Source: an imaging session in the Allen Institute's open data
# VIP interneurons in four visual areas switch on together but see differently

A small patch of moving stripes appears in front of a running mouse. In the rostrolateral visual area (RL), most VIP interneurons that watch that part of the screen become more active. In the anterolateral area (AL), which watches nearly the same spot, most become less active. The cell class, the stimulus and the moment are the same, and the sign is opposite.

VIP cells are often described as a single arousal switch for the cortex. In this mouse that was half true. Almost all of them turned on when the animal moved, and most surged when the scene changed. But the cells at each of four sites also had their own answer to a patch, a direction of motion and a running speed. This is one session in one animal, with one site per area, so "area" below always means that one site.

## The circuit and the experiment

VIP cells, named for the vasoactive intestinal peptide they make, are inhibitory neurons concentrated in the upper layers of cortex. Other work has shown that they mainly inhibit somatostatin interneurons, which in turn inhibit the excitatory pyramidal cells. An active VIP cell therefore tends to release a brake on its neighbours. Somatostatin cells also inhibit VIP cells, so the two classes compete, and a modest change in input can decide which one wins. Only the VIP side of that contest was visible here.

A six-month-old male mouse, whose VIP cells made the calcium indicator GCaMP6f, stood head-fixed on a running disc with no task and no reward. For 69 minutes a two-photon microscope imaged primary visual cortex (V1), AL, RL and the anteromedial area (AM), each at two depths between 136 and 243 micrometres, about 9.5 times a second. There were 77 distinct active cell bodies, counting once any cell seen at both depths: 24 in V1, 16 in AM, 18 in AL and 19 in RL. Activity is given as the percentage rise of fluorescence above a cell's slowly updated baseline (ΔF/F), and differences as percentage points.

The mouse first saw 12 minutes of small grating patches, flashed for a quarter of a second at 81 positions. Then came two minutes each of full-screen drifting gratings, a grey screen and a black screen. The last 51 minutes held 2,024 one-second displays of moving dots. The dots filled the screen, filled only a small central disc, or, most often, moved one way in the disc and another way around it.

The mouse ran almost without pause for the first 27 minutes, at 23 cm/s on average. It then alternated between running and rest, and ended with brief, slow bouts. All the grating results therefore describe a running animal.

## 1. In AL, the receptive field is a zone of suppression

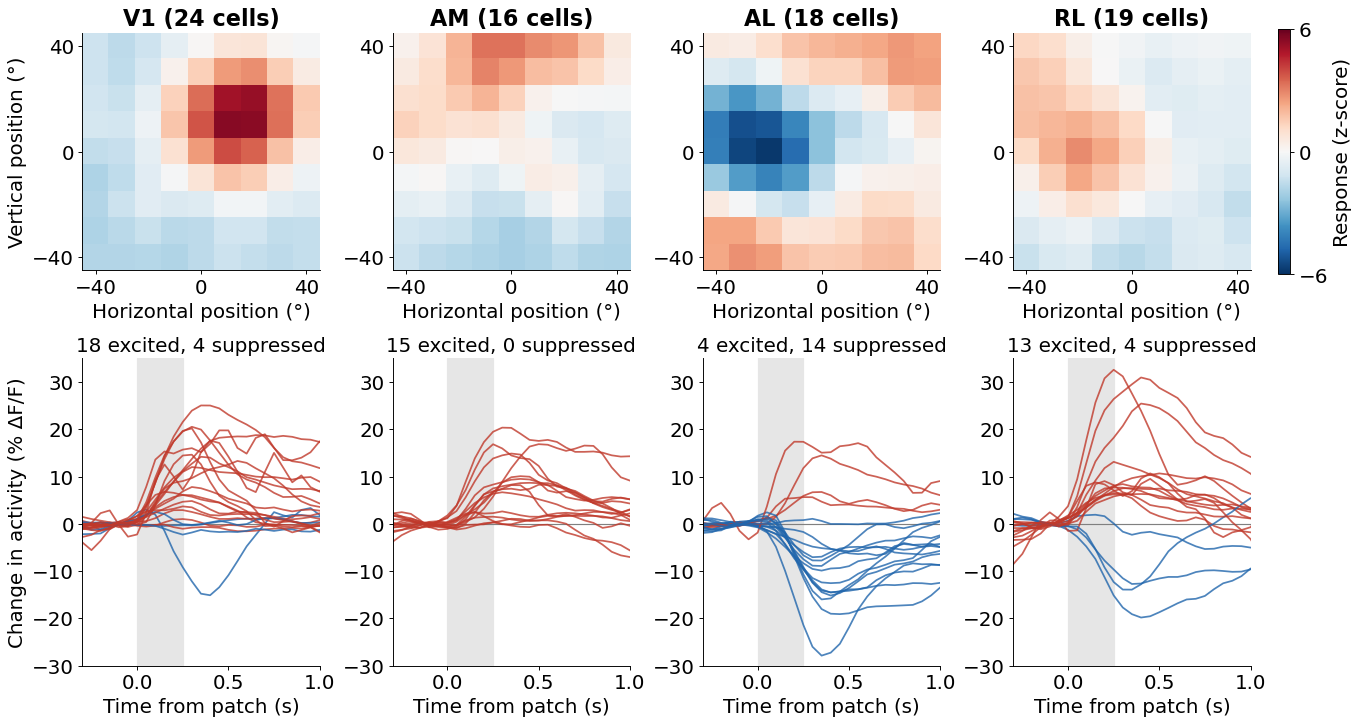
The upper row shows each area's average response to patches across the screen, with red above and blue below the response to the average patch. The lower row follows single cells at their most effective position, using trials that played no part in choosing it.

Of the 77 cells, 72 cared where the patch fell. In three areas the strongest effect was usually excitation: in 18 of 22 such cells in V1, all 15 in AM and 13 of 17 in RL. In AL, 14 of 18 cells were instead suppressed, seven at each depth. They agreed closely on the place, 10 to 30 degrees to one side of the screen's centre. A patch there lowered mean AL activity from 21% to 13% within half a second, whereas distant patches left it steady or slightly higher.

The sign at each cell's most effective position held between the two halves of the mapping period in 70 of the 72 cells. The AL dip was unchanged when running speed was taken into account. It was ten times larger in the cell bodies than in the surrounding mesh of fibres, so it was not background light.

Excitation in V1 and RL was visible within about 0.1 s, and suppression in AL from about 0.16 s. Falling calcium is slow to show, but the delay would also fit an extra step through a local inhibitory cell. In V1, VIP cells are known to favour small stimuli and somatostatin cells larger ones (Dipoppa et al., 2018). A plausible guess is that the balance tips at a smaller stimulus size in AL, so that one patch already recruits enough somatostatin inhibition to win. Such a patch would tighten the brake on AL's pyramidal cells while loosening it in RL.

## 2. In AL, gratings suppress the cells that a screen of dots excites

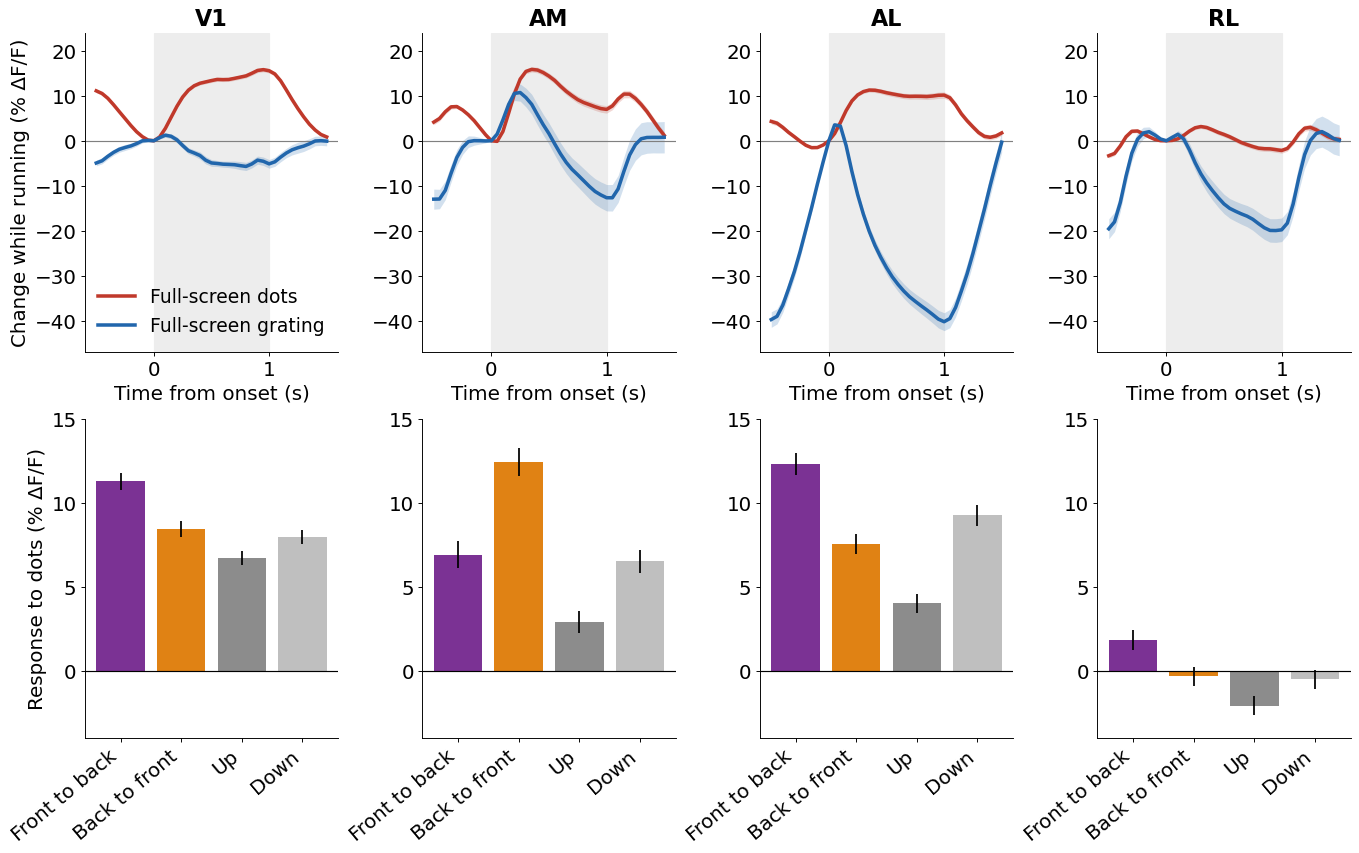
The upper row compares full-screen gratings and dots during running, each measured from the moment of onset. The grey band marks the stimulus.

Gratings suppressed all 18 AL cells. Their mean activity fell from a peak of 52% to 8% during each one-second grating and climbed back through the half-second gap. On a steady grey screen they sat near 17%, so much of this swing was a rebound above their usual level. Activity also fell during gratings in 10 of 24 V1 cells, 9 of 16 AM cells and 11 of 19 RL cells. In AM that fall followed a brief burst and rode on a raised level: AM cells still averaged 40% in the second minute of gratings, against 8% on steady grey.

Dots filling the screen reversed the AL pattern and excited all 18 cells, by 11 points during running. They also excited 22 of the V1 cells and 13 of the AM cells. RL was divided, with five cells excited and seven suppressed. The AL excitation built up over the session. In the first nine minutes of dots, with the mouse still running at 22 cm/s, it was about 5 points and reliable in only nine cells.

Dots confined to the central disc acted more like the patches, lowering AL activity from 29% to 11% during movement. Part of that fall was the previous response fading, but activity climbed again as soon as the disc vanished.

V1 VIP cells are known to respond to faint gratings and to be suppressed by strong ones, which drive somatostatin cells (Millman et al., 2020). A screen of scattered dots may act like a faint grating, engaging VIP cells without rousing their rivals. Brightness is an alternative. The dots appeared on black and added enough light to constrict the pupil, whereas the gratings replaced grey.

VIP cells also ramp up between familiar images in trained mice, with no major difference reported between V1 and AL (Garrett et al., 2020). Here the swing was about six times larger in AL than in V1. It needed no practice with the rhythm, since AL activity rose from 31% to 55% in the very first gap. Release from inhibition is a simpler explanation than anticipation.

## 3. AM prefers the opposite direction of motion

The lower row of the same figure shows responses to four directions of the large dot field, whatever the disc was doing. The direction names assume the institute's usual screen layout. Direction mattered to 69 of the 77 cells. V1 and AL favoured front-to-back motion, the way the world slides past an animal moving forward. V1 responded with 11.3 points to that direction and 8.5 to its opposite, and AL with 12.3 and 7.6. RL leaned weakly the same way.

AM was reversed, giving 12.4 points to back-to-front motion and 6.9 to front-to-back. Back-to-front was the best direction for 11 of its 14 tuned cells. The four areas did agree on upward motion, which was the worst direction for 40 of the 69 tuned cells and the best for only two.

These preferences lasted. Of 62 cells tuned in the first 25 minutes of dots, 44 had the same best direction in the second 25, and the median correlation between early and late tuning was 0.92. The population identified the direction on 64% of single held-out trials, where chance is 25%.

The dots also nudged the eyes and the running speed, but eye, pupil and wheel together identified the direction on only 31% of trials. Allowing for them left all four biases in place. AM's bias was 8.6 points during movement and persisted, at about 4 points, in sustained rest. V1's was less secure, vanishing in the subset of trials in which both mouse and eye were still.

Millman and colleagues found a front-to-back bias in V1 VIP cells using faint gratings. This session extends it to dots and to AL. Eight of 22 tuned V1 cells preferred the opposite direction, but most displays had a conflicting centre, which diluted V1's bias. It was about 2 points in those displays and 7 when the whole screen moved together. VIP cells may inherit such biases from the excitatory cells that they pool. One speculation is that the AM circuit favours motion which the animal's own forward running cannot explain.

## 4. Conflicting motion leaves only a small mark

Averaged over directions, most VIP cells ignored the conflict between disc and surround. Only five of 77 responded differently to conflicting and uniform motion, four more strongly and one less. Overall order in the motion added little either. V1 cells gave 9.0 points to fully coherent dots and 9.6 to dots moving at random.

The clearest exceptions lay in AL and V1. AL's response grew with the angle between centre and surround, from 7.0 points at 45 degrees to 11.2 when they were opposed, against 7.6 for uniform motion. Seven V1 cells were tuned to the direction inside the disc. One V1 cell with a nearly central receptive field dropped from 42 points to 15 when the centre disagreed.

The weak result probably owes much to geometry. The typical receptive field lay 30 degrees from the centre of the screen, and only nine cells had an excitatory field within 15 degrees of it. Most cells were looking at the surround. AL's graded response could reflect input from pyramidal cells that signal a motion boundary, but that is a guess.

## 5. Even slow movement turns nearly every cell on

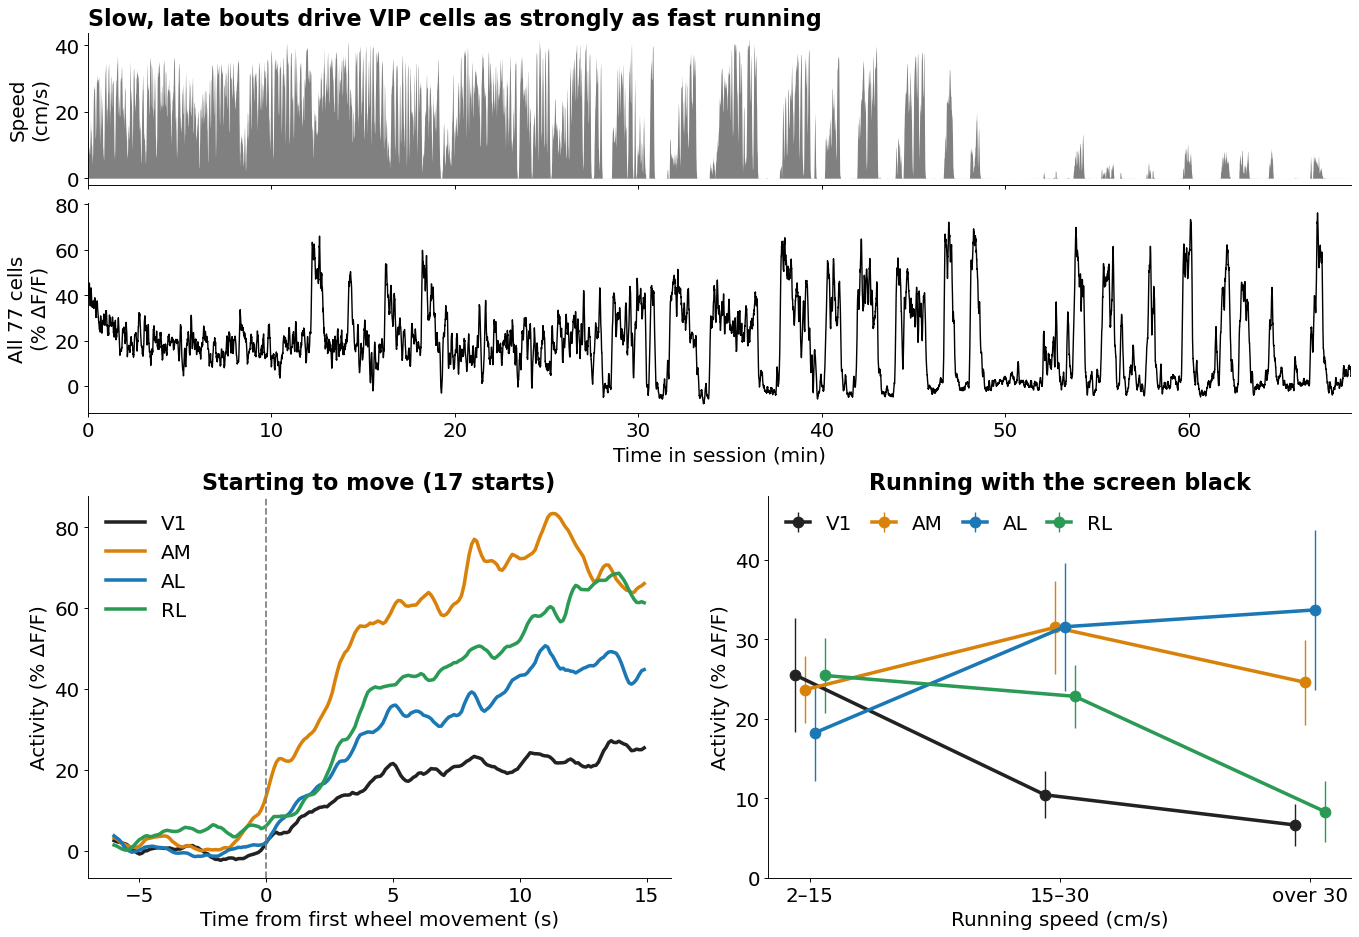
The top two traces show speed and mean activity over the whole session. The opening run looks weak largely because unbroken running raised the baseline. During the dots, 75 of 77 cells were reliably more active in movement than at rest, and none was less active. Resting activity was 1 to 3% in every area. In movement it was 19% in V1, 31% in AL, 35% in RL and 46% in AM.

That much is expected of VIP cells (Pakan et al., 2016). What stands out is how little movement it took. Between minutes 28 and 47, bouts averaged 20 cm/s and the cells averaged 36%. Later bouts, which may have included fidgeting or grooming, averaged under 5 cm/s and the cells reached 46%. But activity sags during long runs, and early in a bout the two periods were equal, at 45% and 47%.

Pupil size did not account for the switch. At similar pupil sizes, activity was 40% in movement and 4% at rest. Shaking of the brain is also unlikely: the median cell body brightened by 23% in movement, while inactive structures in the same images changed by 1%.

Movement also tripled the response to dots in V1, AM and AL, from 3.8 to 11.2 points. From the first to the last quarter of the dot period that response grew from 7.7 to 16.4 points in movement and from 2.3 to 4.4 at rest, and it doubled in raw fluorescence too.

The cells mostly followed the movement rather than leading it. Over 17 starts from rest (lower left), they took about 2 to 3.5 s to reach half of their eventual level. Only AM clearly rose beforehand, by 7 points in the last half second or so, a tenth of its full rise. This is tentative, because it appeared in only 11 of the 17 starts and a change of posture could precede any turn of the wheel. After a stop, activity halved in about 2 s and was back at rest by 10 s.

Acetylcholine is a likely driver. Cholinergic axons in visual cortex report whether a mouse is moving better than how fast (Yogesh and Keller, 2024), which matches a signal that is fully on during a slow shuffle.

## 6. Within a run, the areas follow speed differently

Once the mouse was moving, faster running went with different changes in different places, even with the screen black (lower right of the same figure). From slow running, at 2 to 15 cm/s, to fast running, above 30 cm/s, V1 activity fell from 26% to 7% and RL activity from 25% to 8%. AL activity rose from 18% to 34%, and AM showed no steady trend.

These values come from only 100 s, but the cells behaved similarly during the patches minutes earlier, though much more weakly in V1 and AL. Their individual relations to speed correlated at 0.72 between the two periods. RL was the most consistent area. Its activity fell with speed during patches, grey, black and dots alike, with correlations of −0.44 to −0.65.

Speed changes came with eye movements. With the screen lit, when the eye could be tracked, allowing for gaze and pupil removed AL's positive relation and most of V1's negative one, while RL's survived. So RL VIP cells seem most engaged by slow or hesitant locomotion, and V1 and AL may be following something that accompanies speed. In either case, one uniform arousal signal cannot by itself push areas in opposite directions. Area-specific motor input or local inhibition probably acts on top of it.

## 7. A change of scene sets off a surge lasting tens of seconds

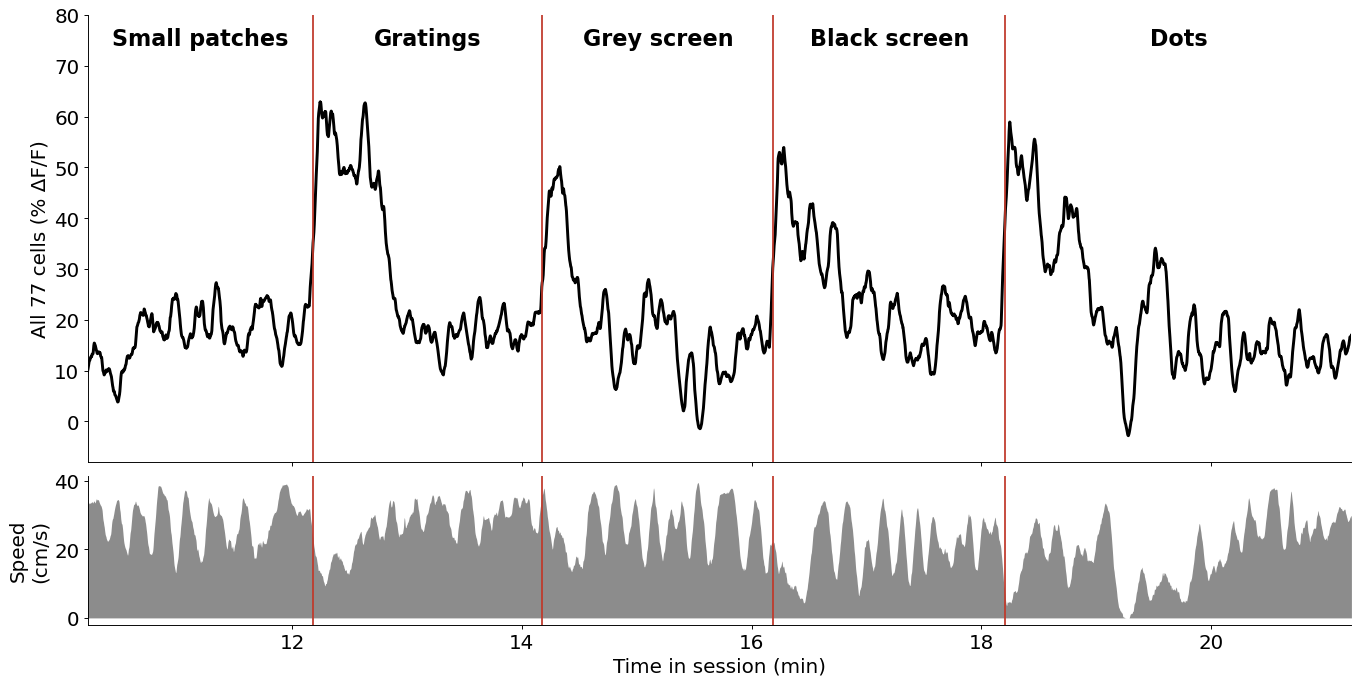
Four times the whole screen changed character while the mouse was already running, and each time the VIP population surged. In the first 30 s of gratings, activity averaged 55%, against 18% in their second minute. The corresponding values were 31% and 13% for the grey screen, 39% and 18% for the black screen, and 44% and 16% for dots. Each time, between 59 and 67 of the 77 cells were more active early than late.

The surges subsided after 19 to 44 s, and the population average, though not each area, returned to much the same level whatever was on the screen. No other half minute of the long opening run, apart from the start of the recording, exceeded 28%. The mouse tended to slow down at these changes, but comparing moments of equal speed gave nearly identical numbers. The pupil was smaller during the grating surge than afterwards, but larger during the grey one.

Not every change worked. When the small patches gave way to ten seconds of plain grey, just before the gratings, activity stayed at 19%. The areas also took unequal shares. The arrival of gratings drove AM to 125% and barely raised V1. Their departure raised only AL, from 10% to 51%, and V1, from 0% to 22%. The gratings had left those two quietest, so this surge may be a rebound from suppression.

Novel images are known to drive VIP cells more than images made familiar by days of training (Garrett et al., 2020). These surges may be a fast relative of that effect, in which a large change of context releases the cortical brake until the new scene becomes ordinary. Each change happened only once, so surprise cannot be separated from slow adaptation to contrast and brightness.

## What the cells add up to

These VIP cells carried a shared, slow signal that the animal was moving, and they surged, in a varying mix of areas, when its surroundings changed. On top of this they carried fast signals that depended on where they sat. Five properties were enough to assign 54 of the 77 cells to the right area, where shuffled labels gave about 18. They were the sign of the receptive field, the responses to gratings and to dots, the horizontal direction bias and the relation to speed. The rule learned at one depth placed 50 cells correctly at the other, although the properties were chosen after seeing the data.

A reasonable reading is that the animal's state decides when VIP cells can release the brake, and that the local circuit decides for which stimuli they do so. The four sites also viewed partly different regions of space and may have held different VIP subtypes. Whether suppression in AL and the reversed preference in AM belong to those areas in general needs other mice.

